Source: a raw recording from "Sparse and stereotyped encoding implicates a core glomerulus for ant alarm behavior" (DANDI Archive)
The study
The authors image odour-evoked calcium responses in the antennal lobe, the brain's first smell centre, of living clonal raider ants (Ooceraea biroi), and ask how alarm pheromones are represented across its glomeruli and how alike this is between individuals.

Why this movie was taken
It is one recording of many, in which ants received alarm pheromones, general odorants or paraffin oil (negative control). This ant, a worker 92-99 days into adulthood from the unilateral alarm pheromone set, received 12% 4-methyl-3-heptanone, an alarm pheromone, from 2.3 to 7.3 s. GCaMP6s is expressed in olfactory sensory neurons, whose axons end in the glomeruli; it brightens as calcium rises. Two-photon, right antennal lobe; up is lateral, right is anterior (the picture may be rotated or mirrored). Left panel: fluorescence, dim planes brightened. Right panel: largest rise over the first two volumes, black 0% or less to white +150%; falls are not shown. Maximum projection of 8 of 33 planes, 15 µm apart, depths 35-140 µm, so depth is lost. 40 volumes, about 1.2 s apart, 0-47.18 s; 0.385 µm per pixel. Sideways shifts were corrected; depth drift and bleaching were not, and movement can cause speckle or bright edges in the right panel. The recording was not chosen for what it shows and may be uneventful.

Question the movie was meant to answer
Does calcium in the antennal lobe change around the odour stimulus, and if so where, when and for how long?

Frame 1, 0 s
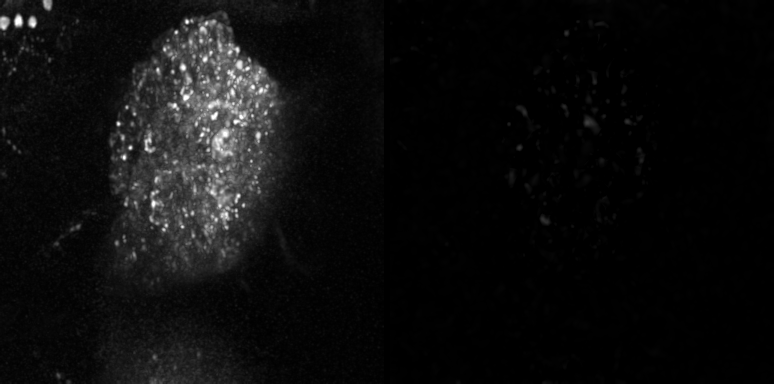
The antennal lobe fills the middle of the field as an oval mass of neuropil, built from the axon endings of olfactory sensory neurons that run in from the antenna. In ants, as in other insects, neurons expressing the same odorant receptor generally converge on one glomerulus, where they drive projection neurons and local interneurons. Odour identity can therefore be read as which glomeruli become active. Clonal raider ants have about 500 of them, and overlap in this projection hides most of their borders. GCaMP6s sits in the sensory neurons, so this movie reports the input to the lobe, not its output. The test is whether 4-methyl-3-heptanone, arriving at 2.3 s, raises calcium in a few glomeruli or in many.

For now the lobe is at rest. Resting GCaMP6s fluorescence outlines the neuropil, and the many bright puncta in it are probably axon swellings or clumped indicator; brightness alone does not mark activity. A few bright round bodies and beaded fibres lie outside the lobe, their identity uncertain. The change map shows only faint, scattered patches, as expected because this volume is part of its own baseline. These could be spontaneous firing, noise or slight movement, so none counts as a response.

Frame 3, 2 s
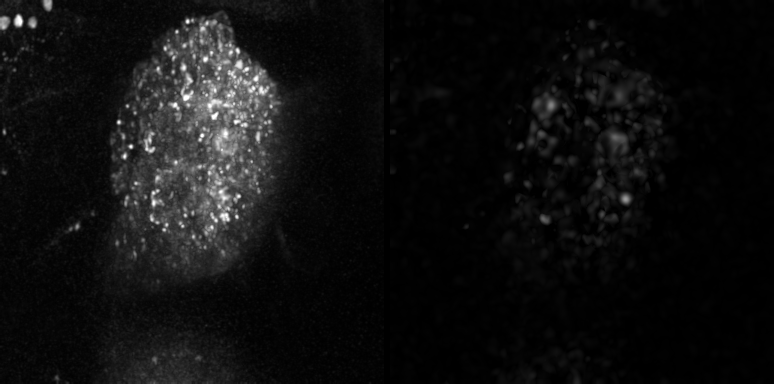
The sensory axons show a weak, widespread rise in apparent calcium, but I would not yet call it an odour response. This volume starts close to the 2.3 s onset, so it could include the first moments of 4-methyl-3-heptanone. Two or three rounded patches, of a size that could fit single glomeruli, stand out from faint speckle across the lobe, and a much smaller spot in the anterior-medial part is the strongest point.

Three things argue for caution. The patch near one edge of the lobe had already appeared at about 1 s, before the odour, so spontaneous firing or movement probably started it. This is also the first volume that is not part of its own baseline, so some speckle would appear here even in a silent lobe. And the tissue seems to have shifted slightly in depth: a bright ring-like structure inside the lobe blurs, fibres outside it change in visibility, and faint change appears beyond the neuropil. Such a shift could mimic a calcium rise.

True odour-driven input should grow, or at least persist, in the same glomeruli over the next volumes, whereas movement should flicker or change place.

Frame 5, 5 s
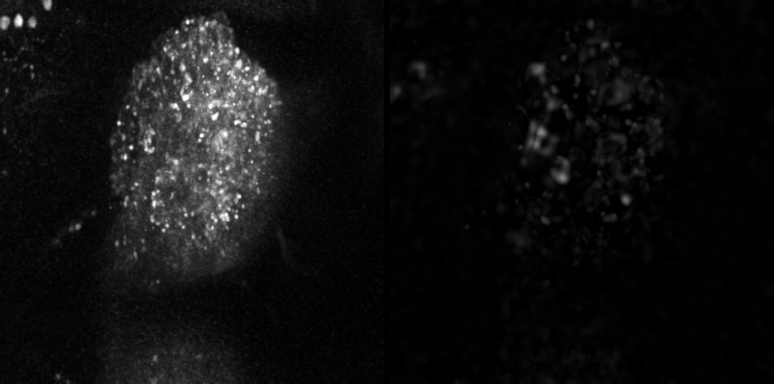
Sensory axons in a few glomeruli now possibly carry an odour-driven calcium rise, the first glomerulus-sized change here that passes the persistence test. In the volume after 4-methyl-3-heptanone onset, one glomerulus-sized patch appears toward the lobe's posterior side (if the stated orientation holds), and a neighbouring cluster, only faint at 2 s, strengthens. Both hold their place and shape at about 5 s, with the odour still on. If they are responses, the pheromone opens odorant receptor channels in the antenna, and the resulting spikes bring calcium into the axon endings. However, another trial of this odour in the same ant shows no comparable rise in the posterior cluster, so spontaneous firing remains open.

The rest of the lobe does not clearly join in. The earlier edge patch and central patch fade and the widespread speckle thins, so that 2 s rise was probably movement, a baseline effect or spontaneous activity. The small anterior-medial spot also weakens but stays. So far the input looks sparse, and the rise is moderate.

A new posterolateral edge patch appears at 5 s. A change outside the neuropil coincides with it, so tissue shift could contribute, but the same place begins to brighten at 5-6 s in the other trial, which makes a response more likely.

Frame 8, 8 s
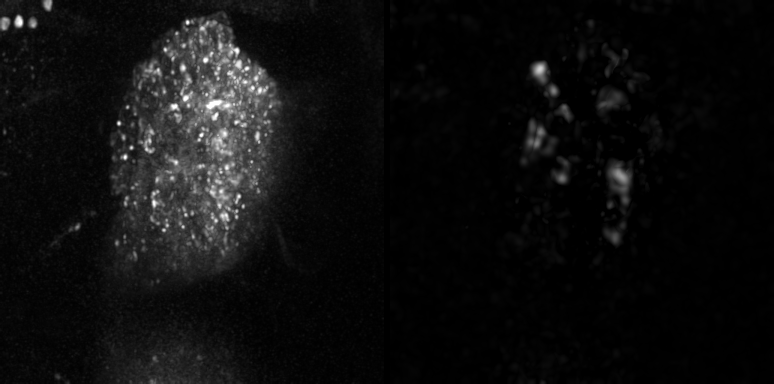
Calcium input to the lobe is still building and now arrives in at least two phases, so the response looks more widespread than at 5 s, though still sparse. The posterior cluster holds nearly steady, while the patch at the posterolateral edge doubles between 5 and 7 s and then begins to level off, as two small spots strengthen in a line running from it toward the lobe's centre. A second group emerges farther anterior, in the medial half, at about 6 s, then strengthens quickly and gains a fainter medial patch by 7-8 s. A dim, rounded lateral patch is also established by 7-8 s, but it overlies a bright curved structure, so I count it only as possible.

Because the anterior-medial group began before odour offset at 7.3 s, it is not purely an OFF response. Probably these sensory neurons are less sensitive to 4-methyl-3-heptanone or respond more slowly. High calcium just after offset is plausible, given lingering odour and slow GCaMP6s decay.

I would now count the edge patch as a probable response: it grew while the change outside the neuropil faded. The edge and anterior-medial sites also brighten at similar times in another trial of this odour in the same ant, which makes depth drift an unlikely cause of either. The posterior cluster lacks that support.

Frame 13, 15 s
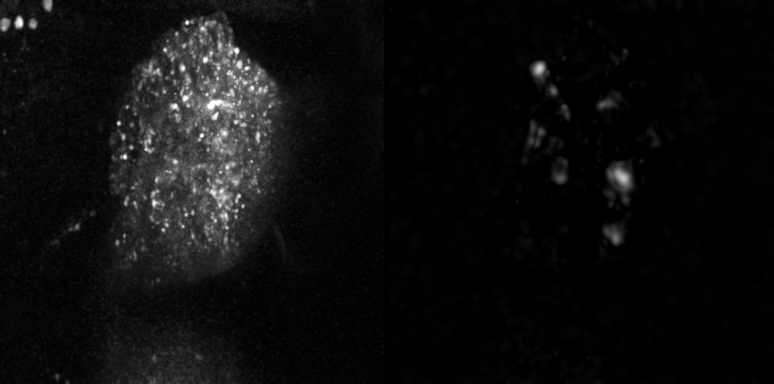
The calcium input has split into glomeruli that are recovering and glomeruli that stay active almost 8 s after odour offset. The posterior cluster, among the first to respond, fades gradually, and a neighbouring glomerulus dims after about 10-11 s, as expected once receptor drive falls. In contrast, the posterolateral patch brightens to a peak at about 12-13 s, after a brief dip near 10 s, and only then eases, while the large anterior-medial patch and the smaller one medial to it keep climbing to the end of this interval. The dim lateral patch persists with little change.

Slow GCaMP6s decay could blur the offset but should not sustain a rise this long by itself. Probably these sensory neurons are still being driven by pheromone lingering around the antenna, or keep firing after it has gone; in flies too, sensory axons can show calcium signals that outlast the odour (PMC5960692). More sensitive receptors could hold on longest. Slow depth drift could also leave fixed patches, so a later return to baseline matters. The recruited set is still sparse: a faint anterior patch comes and goes, so I would not count it.

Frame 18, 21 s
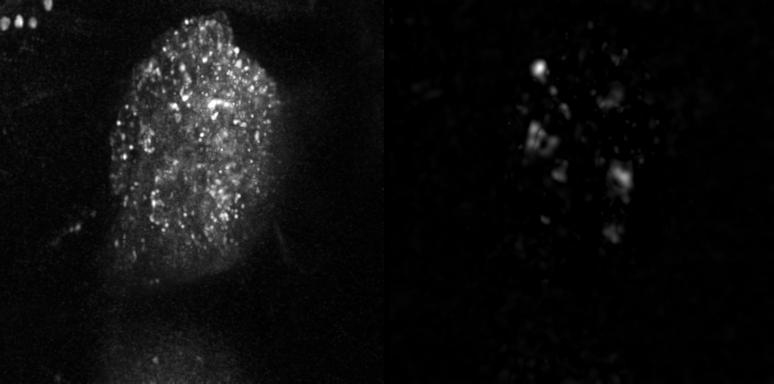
Calcium stays raised in several of the recruited glomeruli about 13 s after odour offset, while slow tissue movement begins to cloud the picture. The smaller medial patch fades from about 17 s, as expected if its sensory axons are losing drive. The large anterior-medial patch has now passed its peak and is more than a quarter weaker by 21 s, whereas the posterolateral patch brightens again to about 18-19 s before easing, so the decline I described at 15 s was only a dip.

One part of the posterior cluster, which had been recovering, strengthens and widens at 19-21 s, while the neighbouring posterior glomerulus stays low. Fine speckle spreads across the lobe at 17-18 s and puncta change in visibility, so some depth shift is likely. Yet the speckle thins again as the cluster brightens, and the cluster regains the barred shape it had at 5 s. Renewed firing in those axons is therefore plausible, though it comes too late to time-lock to the odour.

The dim lateral patch, raised since 7-8 s, swells at 17-18 s together with the speckle and then falls back, so I would not count the swell as a fresh response, nor a new small medial spot. Long-lasting input remains the likelier reading for the two strongest patches, since both were established before this shift.

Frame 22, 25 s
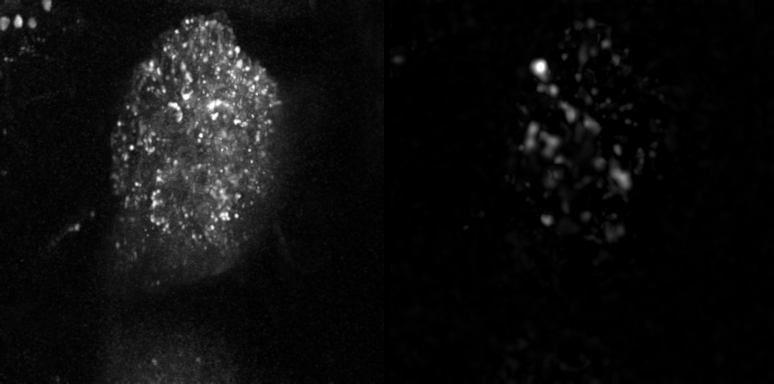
Tissue movement now dominates, so the spread of apparent calcium at 24-25 s, about 17 s after odour offset, is probably not new pheromone input. Small spots flare at 22 s, mostly thin at 23 s, then multiply across the lobe. As they do, puncta appear among the round bodies outside the neuropil, the outside fibre sharpens and the curved bright structures inside change shape. Sensory axons would not be expected to switch on together with unrelated structures outside, so a shift in depth fits better than a late second wave of firing.

The large anterior-medial patch holds its place but narrows and dims slightly, consistent with slowly waning input. The dim lateral patch fades to near background, ending a long, weak rise that I count only as possible. The posterior cluster reaches its rebound maximum at 22-25 s, the more posterior part first, but it also breaks up in shape as the tissue shifts, so this peak cannot be read as firing alone.

The posterolateral patch reaches its brightest yet during this shift. Its early rise still looks like a response, but its present level is no longer good evidence of lasting activity.

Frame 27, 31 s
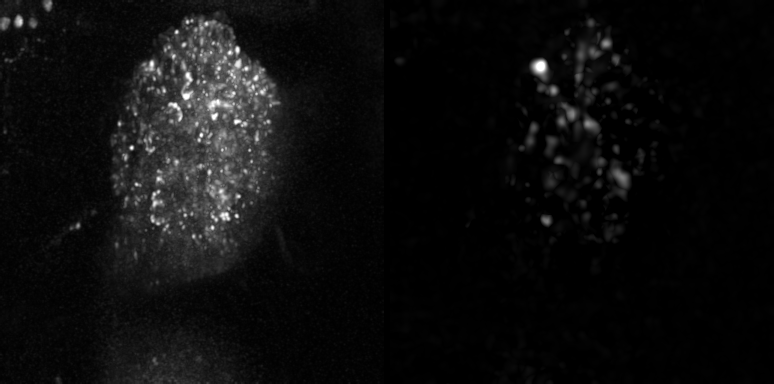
Sensory-axon calcium in the posterior cluster is running down, while most other patches barely change up to 31 s, about 24 s after odour offset. Both main glomerulus-sized parts of the cluster dim, the more anterior one most clearly from 28-29 s. Because their neighbours hold steady, a uniform shift in depth would not easily explain this selective loss; I read it as probable recovery, resuming the decline interrupted by the rebound from 19 s.

The small spots that multiplied at 24-25 s mostly stay in place instead of flickering. The tissue has therefore probably settled at a slightly different depth from the baseline, leaving a fixed false pattern. The central patches may belong to it, and a faint lateral arc that comes and goes at 28-31 s is not an event.

The anterior-medial patch holds until about 30 s, then softens slightly. The core of the posterolateral patch is at the map's ceiling, but its raw fluorescence, which is not capped there, is also level, so no decline is being hidden. Continuing input and a depth offset still cannot be separated there.

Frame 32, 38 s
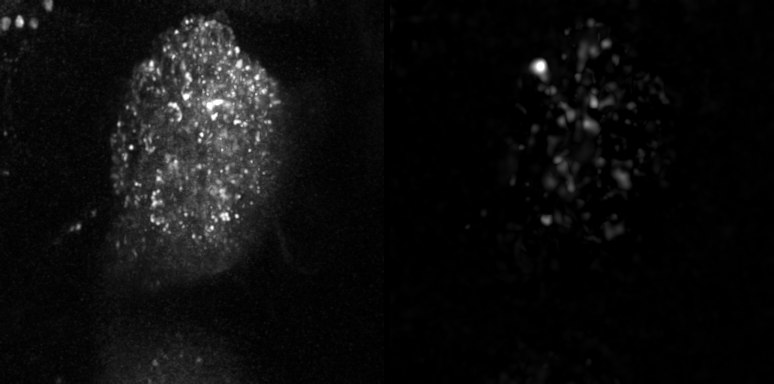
Sensory input to the early and intermediate responders keeps waning, about 30 s after odour offset, with no convincing new recruitment. The posterior cluster dims further, especially its more posterior part, and the anterior-medial patch loses brightness slowly from about 34 s. This extends the recovery I described at 31 s and fits sensory axons losing their drive at different rates.

The main newcomer is probably not olfactory. At 34 s a compact spot appears lateral of centre beside the faint arc I dismissed at 31 s; the arc strengthens too, so it was more than a passing flicker. Both persist, easing by 38 s. However, the bright curved structure there changes shape and brightens as its neighbour fades, and the fibre outside the lobe becomes longer in view, so a further depth shift is likelier than late firing, though local spontaneous activity cannot be excluded.

The posterolateral patch holds almost level, with only a slight easing at 38 s that shows in its raw fluorescence as well as in the map. Its recovery has at most just begun.

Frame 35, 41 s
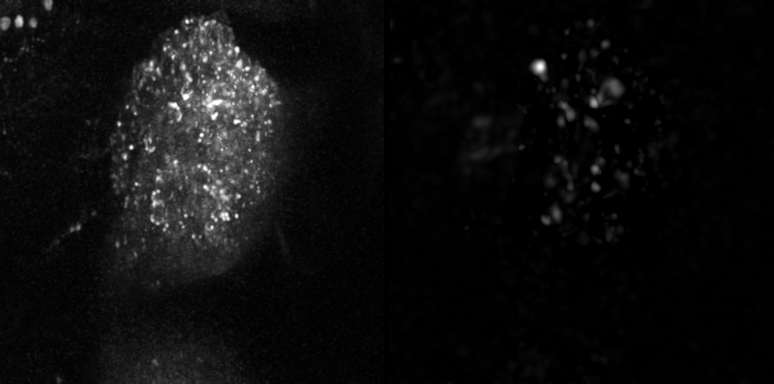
Sensory axons in the anterior-medial patch keep losing calcium, now clearly dimmer about 34 s after odour offset, and the posterior cluster fades to near nothing. The posterolateral patch now declines too: its map signal falls by about a fifth from 38 to 41 s, its saturated core almost vanishes, and its raw fluorescence drops as well. This is the first clear easing there, consistent with sensory axons losing drive, although a central patch that I doubted was olfactory dims from 40 s too, so tissue moving back toward its starting depth could contribute.

One change runs the other way: a rounded, glomerulus-sized patch appears at 39 s in the anterolateral part of the lobe, beside the compact spot and arc noted at 38 s, peaks at 40 s and has begun to ease at 41 s. Its shape and abrupt start suit spontaneous firing of sensory neurons sharing a receptor, and so late a start argues against a direct odour response. Tissue movement remains a rival: small medial spots appear, and by 41 s faint structures emerge outside the posterior edge, where fine fibres come into view. That shift is clearest after the patch appeared, so it weakens the firing explanation without excluding it.

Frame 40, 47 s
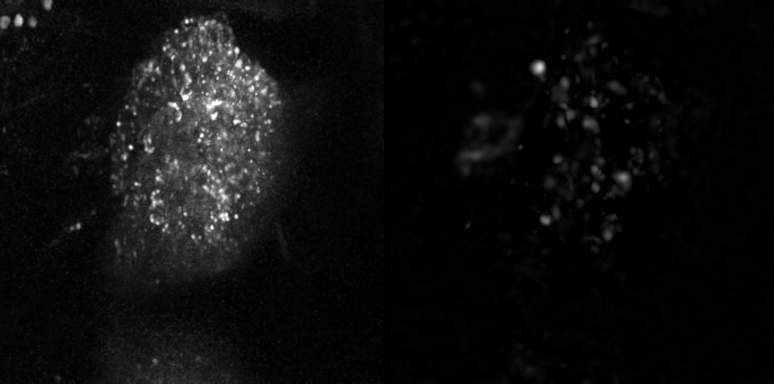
The recording ends without a clean return to rest. The anterior-medial patch, whose decline I read at 41 s as sensory axons losing drive, reverses: it is faint until 44 s, then brightens at the same place through 45-47 s as a smaller spot, almost 40 s after odour offset. So late a rise is hard to assign to the pheromone; renewed spontaneous firing or movement is likelier. In another trial of this odour in the same ant, the site fades to background by about 36 s and stays there, so I still read the earlier fading as recovery.

The anterolateral patch keeps fading and has lost half of its 40 s peak by about 44 s, so its main swell lasted only a few seconds, as a spontaneous calcium transient might, though a faint remnant stays. However, the structures outside the posterior edge brighten sharply at 42 s into a diffuse ring, as fine fibres come into view there, then ease. Tissue shift probably explains this, though activity in those unidentified fibres is possible.

The posterolateral patch is still raised but no longer at the map's ceiling: it settles, with fluctuations, at roughly 60% of its maximum. Overall, the movie supports sparse odour-driven input that outlasted the stimulus, but its true duration remains unresolved.

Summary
Olfactory sensory neurons carry odour signals from the antenna into the antennal lobe, where neurons sharing a receptor generally converge on one glomerulus. GCaMP6s here reports calcium in their axon endings, the lobe's input. Before 4-methyl-3-heptanone arrived at 2.3 s, the lobe was quiet apart from scattered patches that probably reflected movement or spontaneous activity. From about 4 s, axons in a posterior cluster became active. A posterolateral patch appeared at 5 s and built up to 12-13 s, and an anterior-medial group joined at about 6 s, before odour offset at 7.3 s, and climbed to about 15 s. Most of the lobe stayed dark. The posterior cluster then waned, rebounded at 19-25 s, and was largely gone by 38 s. The anterior-medial patch waned slowly, was faint by 39-44 s, and partly rebrightened at 45-47 s. The posterolateral patch rose further to about 28 s, began a clear decline after 38 s, and was still at roughly 60% of its maximum at the end. From 17 s, and especially from 24 s, probable depth shifts spread false spots through the lobe, so late changes are weak evidence of firing.

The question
The movie answers this largely for onset, partly for duration. Calcium rises around the stimulus in a small set of glomerulus-sized regions, as reported for this odour in other clonal raider ants (PMC11265976). The 8 s frame shows this against the nearly dark map at 0 s. The posterolateral and anterior-medial patches are the best supported: in another trial of the same odour in this ant they were the two strongest sites by 7-13 s, with onsets at similar times, while 6-methyl-5-hepten-2-one in this ant raised neither. The posterior cluster did not recur in that trial, so it is only a possible response. Input outlasts the odour: at 21 s, several regions remain raised. In the other trial the anterior-medial site fell to background by about 36 s, which fits its fading here. The posterolateral site stayed bright in both trials, with a further rise as the tissue shifted, so its duration is unresolved. There is still no paraffin-oil trial, the projection prevents counting glomeruli, and falls in calcium would be invisible.

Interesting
1. The posterior cluster starts first here, fades, then rebounds at 19-25 s in a similar place, yet is absent in another trial of the same odour. Its neurons might fire spontaneously, or respond only in some trials, for instance after adaptation. I am confident of the rise, not of its link to the odour. Test: many odour and paraffin-oil trials in one ant with plane-by-plane motion correction, asking whether the cluster is locked to onset.

2. The posterolateral and anterior-medial inputs outlast the odour by many seconds. Their sensory neurons might keep firing, perhaps prolonging an alarm signal, or pheromone might linger; fly sensory axons can also show prolonged calcium after an odour ends (PMC5960692). I am fairly sure of both responses, but not of the posterolateral signal after 24 s, when depth shift adds to it. Test: measure odour at the antenna, co-express a calcium-insensitive fluorophore, and record longer.

3. An anterolateral glomerulus-sized patch appears at 39 s, peaks at 40 s and halves by about 44 s. This could be spontaneous firing shared by neurons with one receptor. Confidence is low, because tissue shifted nearby in time. Test: record without odour, before and after silencing the antenna, and check whether the same glomerulus flares.

